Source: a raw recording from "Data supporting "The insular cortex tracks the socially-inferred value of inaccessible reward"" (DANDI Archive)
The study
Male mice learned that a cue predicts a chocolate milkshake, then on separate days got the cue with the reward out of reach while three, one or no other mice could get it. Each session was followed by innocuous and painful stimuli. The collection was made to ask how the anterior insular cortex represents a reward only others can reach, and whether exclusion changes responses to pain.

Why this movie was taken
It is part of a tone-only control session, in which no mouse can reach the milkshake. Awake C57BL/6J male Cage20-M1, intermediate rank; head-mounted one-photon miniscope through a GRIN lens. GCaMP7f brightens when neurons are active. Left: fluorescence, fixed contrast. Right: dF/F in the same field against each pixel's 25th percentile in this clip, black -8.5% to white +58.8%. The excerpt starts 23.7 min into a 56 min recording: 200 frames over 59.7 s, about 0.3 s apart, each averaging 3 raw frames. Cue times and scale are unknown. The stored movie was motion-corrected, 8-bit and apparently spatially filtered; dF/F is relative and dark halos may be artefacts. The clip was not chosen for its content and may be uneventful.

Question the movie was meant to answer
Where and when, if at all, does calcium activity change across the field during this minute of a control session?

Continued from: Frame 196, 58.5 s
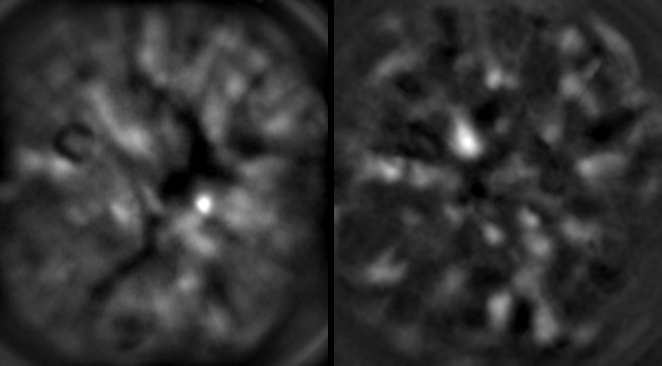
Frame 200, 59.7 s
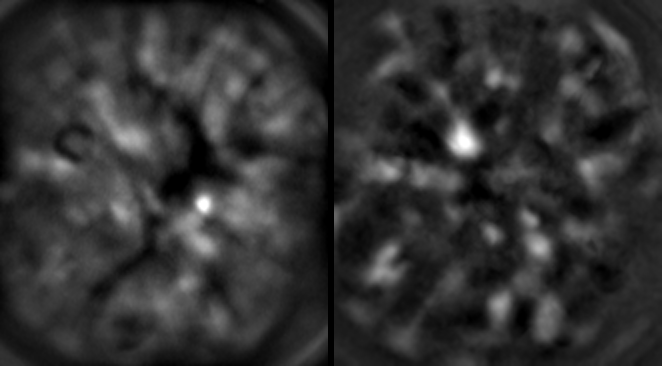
The cell between the ring and the upper vessel is still becoming more active as the clip ends. Its dF/F appears to level off into a rounder source at 58.8-59.7 s because it nears the display limit; raw fluorescence keeps rising to the last frame, though a little more slowly, so continued spiking is still adding calcium faster than it is cleared. The rim cell eases further.

Far below the ring, the source that had eased after 57.9 s strengthens again from 59.1 s, mainly along a second arm that makes it forked. A neighbouring cell or process is probably joining, so this is not the single brief transient suggested at 58.5 s. Below the brightest raw cell, the source that had been fading rises again to 59.7 s, while its inner neighbour only eases.

Deepening dark patches near the ring fit halos of the brightening cell, and a faint streak alongside the lower branch remains unexplained. Over the minute, the network showed shifting, partly overlapping subsets rather than a field-wide event, with no attributable tone response.

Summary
Insular neurons fire, calcium enters, and GCaMP7f brightens and then dims more slowly than the spikes stop, so each source reports recent, blurred firing. Over the minute, activity passed among partly overlapping subsets. Central sources beside the vessel and across it led at 0 s but faded as peripheral sources rose. A widely spread group was active by 14.1 s, and a cell below the ring, climbing from about 11.7 s, peaked near 17.7 s. The cell at the ring's lower rim rose slightly near 2 s, again near 11.7 and 24.6 s, then climbed in two steps to its maximum at about 36.6 s. From 37 to 48 s, peripheral sources across the vessel, a cell at the lower branch and the tissue near it were recruited. The rim cell rose again near 42.6 and 51 s, and a cell between ring and upper vessel led from about 57.6 s, still brightening at the end. Several sites were reused, including one across the vessel that was active at 0 and 55 s. Rigid movement and defocus were negligible; neuropil, overlap and filter halos remain.

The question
Largely answered. Calcium activity changed throughout the minute, at scattered sites in the centre and periphery, with staggered onsets and no field-wide event. Among about 110 sites, no second held more than 12 onsets, roughly what independently timed bursts would give, so shared input is possible but not shown. The clearest changes pair a strong dF/F source with raw brightening: below the ring at 12–18 s, at its lower rim at 22–37 s, in the pair across the vessel at 38–45 s, at the lower branch at 36–45 s, and between ring and upper vessel from 55 s. Signals at the vessel junction rise fast and decay slowly, like those of other cells, while the vessel stays in place, so they are probably neuronal, though dim baselines inflate them. Thin streaks along the branch and dark patches are not reliable activity: a dark patch often marks a cell quieter than its usual level, or a halo. Without cue times or comparison of matched events, the movie cannot show a tone response or an effect of exclusion.

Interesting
First, the rim cell rose at least six times, near 2, 11.7, 24.6, 32–37, 42.6 and 51 s, with transients stacking on incomplete decay. It could receive recurring input or have persistent firing. I am confident of repeated activity, but not of its cause. Source extraction with spike inference, aligned to licking, movement and tones, would test this.

Second, close neighbours often separated in time, as in the pair beyond the ring at 10.5–11.4 s and the pair across the vessel at 43–45 s. Finely mixed response types are possible; confidence is moderate because one-photon signals overlap. Two-photon imaging and correlation against distance over the session would help.

Third, almost every source fades over several seconds, far slower than isolated GCaMP7f transients (about 0.13 s decay after ten spikes in granule-cell boutons, PMC12045362), and clips from another mouse's control session and this mouse's exclusion session show the same. Tapering bursts, slow calcium clearance or buffering by the indicator, or summed neuropil could explain this; confidence in any one is low, so slow fading alone should not be read as continued spiking. Comparing cells with different indicator levels, and recording spikes with imaging, would separate them.

